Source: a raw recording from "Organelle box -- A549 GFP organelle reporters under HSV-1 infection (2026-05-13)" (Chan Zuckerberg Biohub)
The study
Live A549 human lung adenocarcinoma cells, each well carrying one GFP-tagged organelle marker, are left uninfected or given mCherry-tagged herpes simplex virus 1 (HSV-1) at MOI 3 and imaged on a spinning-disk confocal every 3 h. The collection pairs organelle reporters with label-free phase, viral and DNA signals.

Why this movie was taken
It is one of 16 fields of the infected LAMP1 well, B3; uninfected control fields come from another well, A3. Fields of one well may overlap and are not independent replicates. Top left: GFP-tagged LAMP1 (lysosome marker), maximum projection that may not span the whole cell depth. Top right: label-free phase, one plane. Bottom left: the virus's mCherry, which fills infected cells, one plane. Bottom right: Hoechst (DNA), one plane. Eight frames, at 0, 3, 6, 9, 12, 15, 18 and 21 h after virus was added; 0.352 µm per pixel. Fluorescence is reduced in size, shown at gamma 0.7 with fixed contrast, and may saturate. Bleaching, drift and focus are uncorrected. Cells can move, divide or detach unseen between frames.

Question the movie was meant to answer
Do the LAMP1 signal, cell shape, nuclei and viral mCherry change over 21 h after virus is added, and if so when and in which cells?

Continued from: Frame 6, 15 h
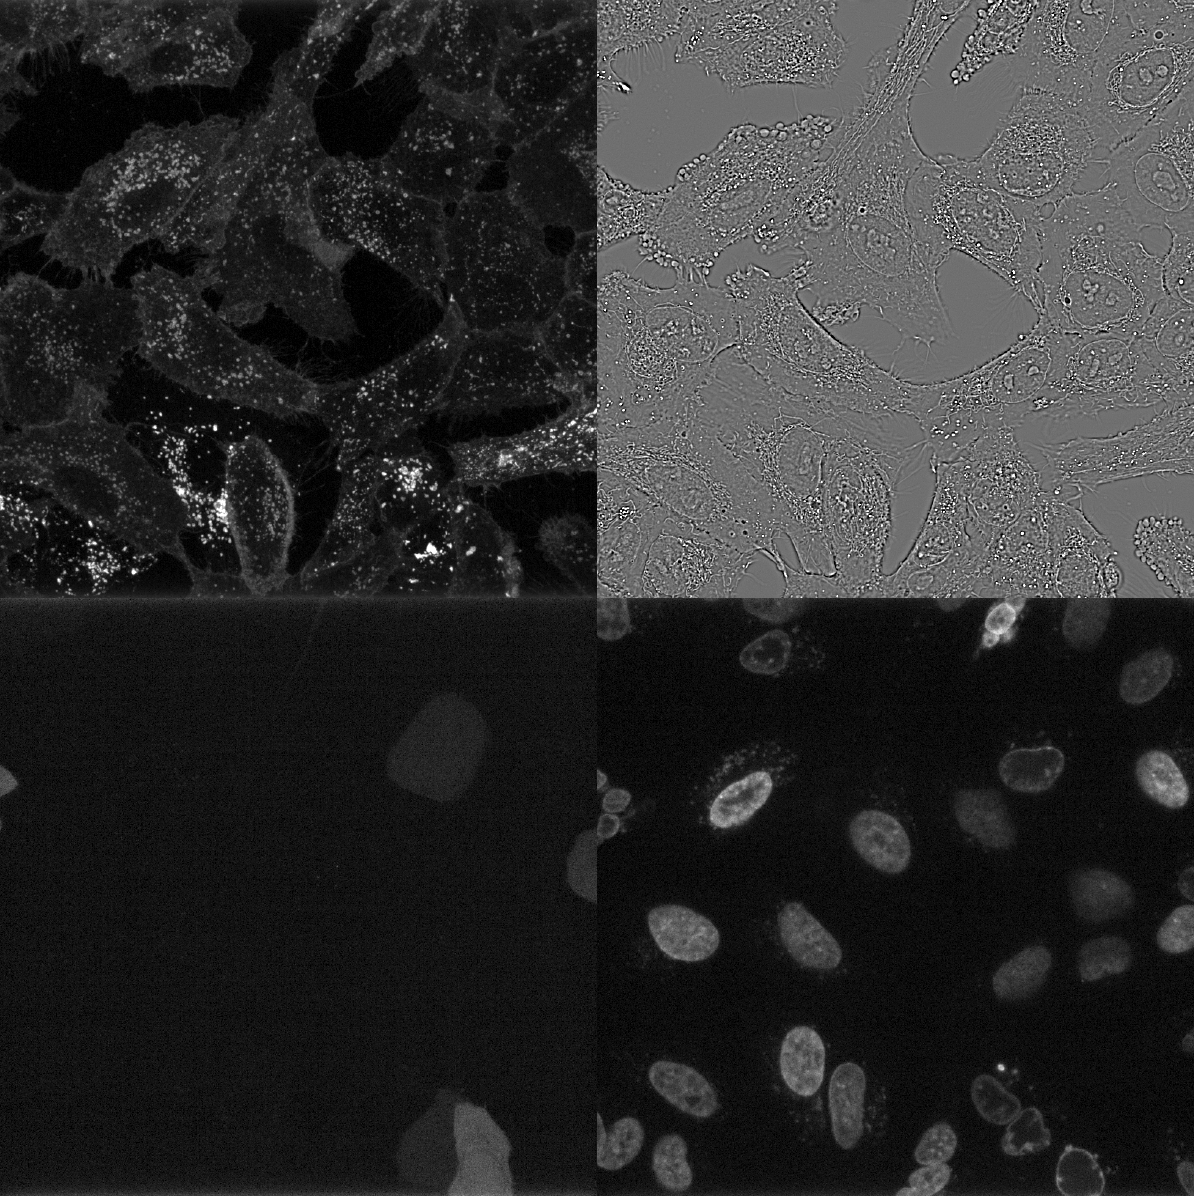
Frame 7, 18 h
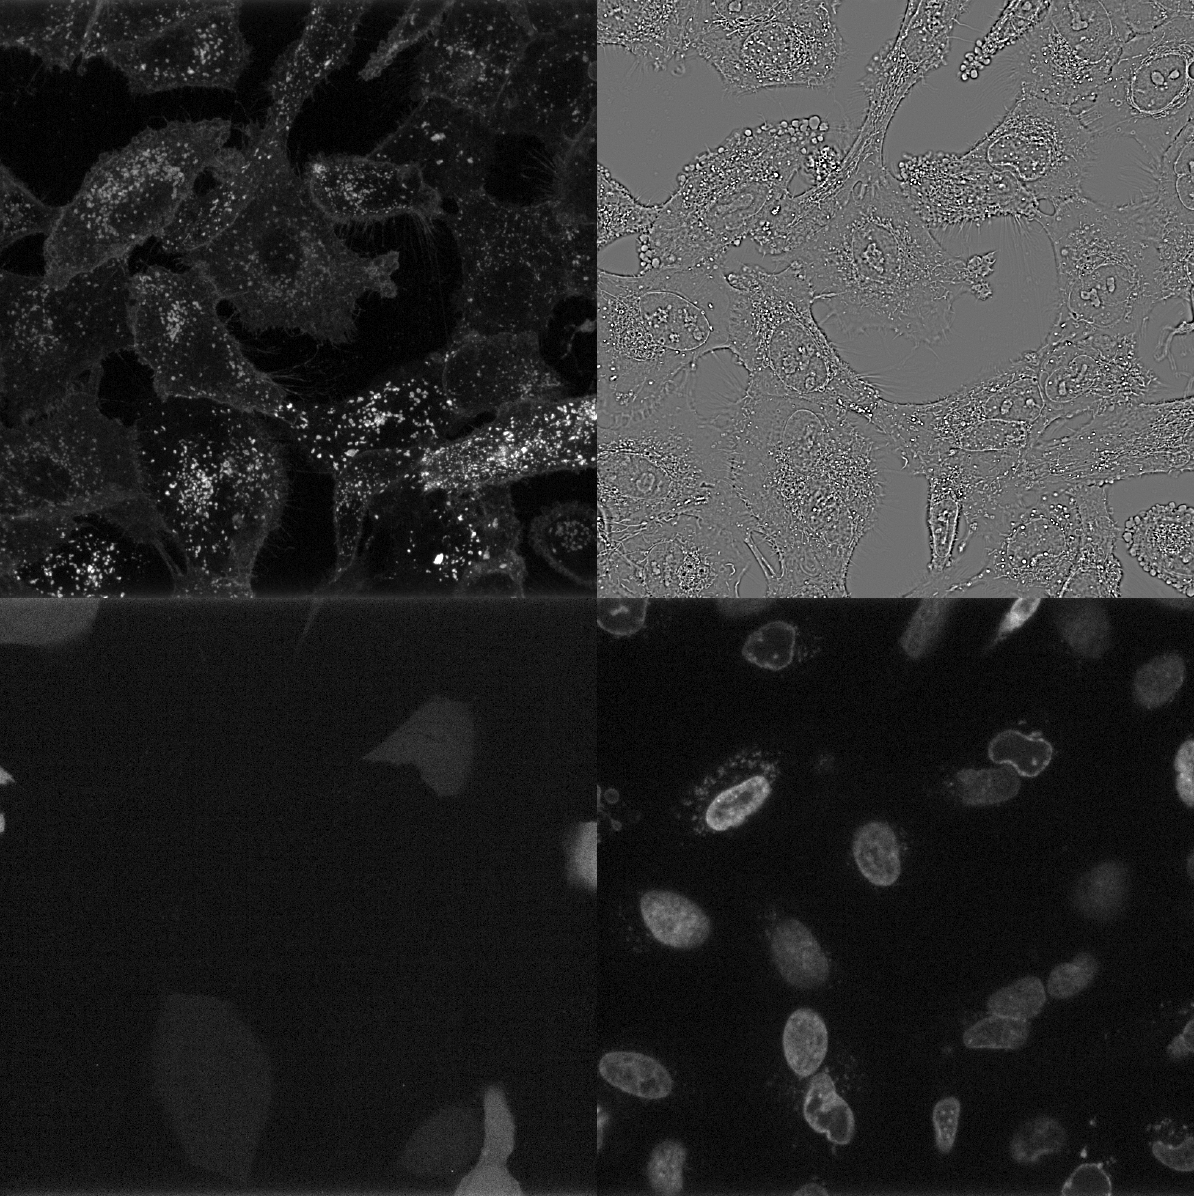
Two neighbouring cells at the lower left now appear to share one cytoplasm and one infection. Neither had mCherry at 15 h; now a faint, even mCherry fills a single outline of about 2,090 µm² covering the territory of both the large low-haze cell and the hazy spindle cell beside it. Inside lie both their nuclei, one smooth and one newly rimmed and lobed, with the bright LAMP1 puncta of the first cell and, at one margin, the haze of the second. HSV-1 glycoproteins can fuse cells [PMC8472851], so fusion is likely, but overlap is not excluded.

The top-left corner cell, faint at 15 h, has brightened about sixfold and its nucleus has a chromatin rim. The upper-right positive cell's nucleus has a sharper rim, dimmer interior and deep indentation facing its neighbour's nucleus, suggesting continued chromatin displacement plus perhaps mechanical pressure. The rimmed nucleus near the top left has hollowed further but still lacks mCherry.

The neighbour beside the upper-right cell has contracted onto fibres, enlarging the mid-field gap, and a lower positive cell has narrowed. In the upper-right cell LAMP1 is now in fewer, larger puncta, about 8 where there were 17, and in the faint lower positive cell the old juxtanuclear cluster has dispersed, so lysosomes are being reorganised in these infected cells, though not all in one way.

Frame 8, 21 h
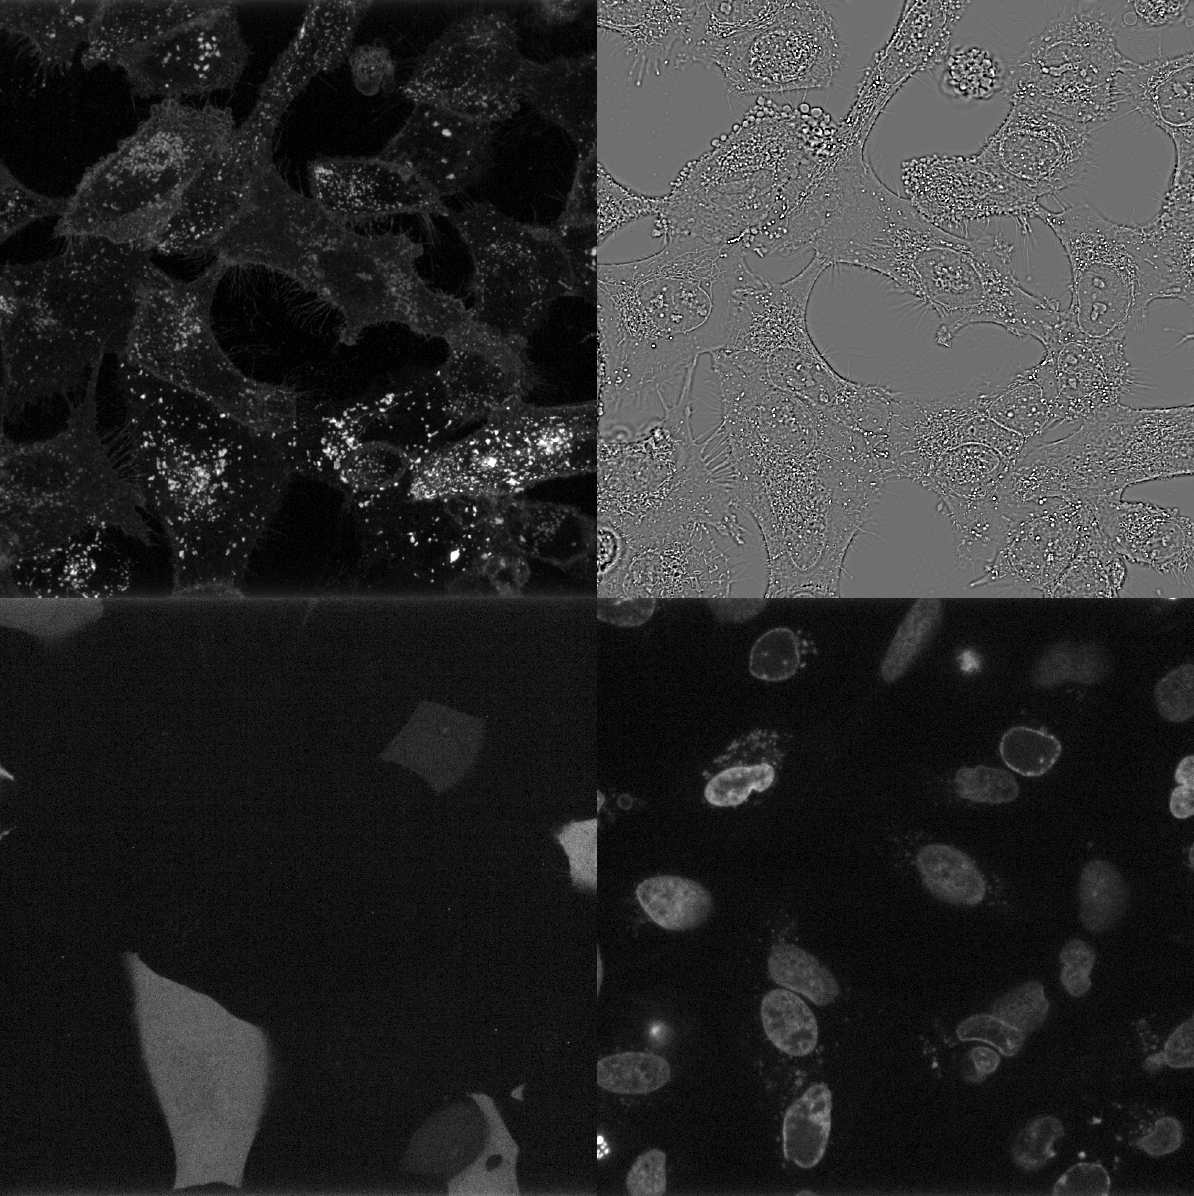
Viral expression is now rising steeply in the lower-left pair: their shared mCherry has increased about sevenfold in 3 h and still evenly fills a single, larger outline, now about 3,110 µm² within the field, around the same two nuclei, the lower one more hollow and rimmed. Their LAMP1 puncta have merged into one central pool between the nuclei, where two pools lay at 18 h. Shared mCherry and mixed lysosomes favour shared cytoplasm, by fusion or another route, over overlap.

The upper-right positive cell's nucleus has rounded out, so its indentation was reversible, probably from pressure or tension, while its interior stays hollow and its mCherry has levelled off. The rimmed nucleus near the top left still lacks mCherry, so my prediction at 15 h remains unmet; its cell's LAMP1 has nevertheless collected into fewer, larger puncta, as in the upper-right positive cell.

The granular ball with compact chromatin near the top is the cell that has been dying since 0 h, now detached from its elongated, blebbed shape and rounded up, so it is not a new death. A mid-field cell has migrated across the gap. At lower right, in another low-haze cell, a small nucleus inside a LAMP1-outlined oval nests against a crescent-shaped, rimmed one. A narrow cell that lay beside it at 18 h is gone from that place, so it may have been taken up, or simply moved over or under its neighbour.

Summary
A549 cells form a migrating epithelial sheet whose LAMP1-marked lysosomes occupy much of the cytoplasm, often concentrating near the nucleus. HSV-1 must express and replicate its genome in the nucleus before producing progeny, so nuclei and reporter can report infection differently. At 0–3 h the sheet filled gaps, with no visible mCherry. Retraction began at 6 h and widespread gaps followed by 12 h, alongside continuing migration. One cell probably divided abnormally, while another was already dying at 0 h and could be followed as the granular, blebbed cell that rounded up at 21 h.

mCherry was first detectable at 9 h in one lower-edge patch, clear in two lower cells and faint at the upper right and left edge by 12 h, and spread to further cells at 15 and 18 h; a lower-left pair brightened about sevenfold from 18 to 21 h. Positive cells remained a minority here, about 17% of cell-covered area at 21 h, against about 40% and 63% in two other infected fields. That is fewer than MOI 3 would suggest if every infection became visible, but MOI 2 gave only about half ICP4-positive fibroblasts in other work [PMC6570482]. Several nuclei developed a chromatin rim and dim interior, consistent with viral replication compartments displacing host chromatin. Two cells with such nuclei gathered LAMP1 into fewer, larger puncta, while LAMP1 clusters lower down predated infection and later dispersed.

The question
This movie answers partly. mCherry clearly changes: absent at 0–6 h, detectable at 9 h, established at 12 h, and present in more cells, at unequal levels, by 15–21 h. Nuclear remodelling is clear in the lower-edge and upper-right cells at 12 h and near the top left from 15 h; three control fields from A3 showed no mCherry and no comparably hollow nuclei in the frames examined. Shape changes from 6 h, with widespread retraction at 12 h and blebbing at 15 h, also in mCherry-negative cells. Control cells bleb and round too, but their sheets filled in over 21 h (bare substrate from 13–34% to 2–5%), whereas bare substrate here fell to below 1% at 3–6 h and rose to about 10%, and two other infected fields also reopened. Net sheet loss is thus associated with the infected well, although no single mCherry-negative cell can be assigned to the virus and the wells differed in starting density.

LAMP1 changes modestly and unevenly. Its diffuse haze within cells fell by about half here and in two sister fields, against about a fifth to under a third in controls, in mCherry-positive and mCherry-negative areas alike; bleaching, unequal starting brightness and density may contribute. Positive areas held larger puncta than negative ones at 21 h in all three infected fields, though here part of that reflects low-haze cells whose puncta were large from 0 h. Attribution still needs replicate wells, single-cell tracking and three-dimensional nuclei; one control well and 3 h sampling limit cause and timing.

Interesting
1. The rimmed top-left nucleus stayed without mCherry through 21 h, whereas in the upper-right cell the rim and a first trace of mCherry appeared together at 12 h. Both cells also collected LAMP1 into fewer, larger puncta. Some infections may replicate DNA yet express the reporter poorly. Moderate confidence; stain for ICP4 and ICP8, and block replication with acyclovir.

2. The lower-left mCherry-positive outline holds two differently remodelled nuclei where two cells lay at 15 h, and their lysosomes merge into one pool. Virus-induced fusion could share cytoplasm without synchronising nuclei. Moderate to good confidence; image membranes in three dimensions at shorter intervals, mix differently labelled cells, and compare gB-null virus.

3. Small Hoechst-positive puncta collect outside several nuclei, most clearly beside one upper-left nucleus from 9 h in an mCherry-negative cell, where at 9–18 h they overlap LAMP1 puncta well above chance. They also occur in uninfected A3 cells from 0 h, so infection is not required, although they become more numerous in the infected fields. Dye trapped in lysosomes is the likeliest explanation; mitochondrial or engulfed DNA is not excluded. Use anti-DNA staining with DNase, and a mitochondrial marker.

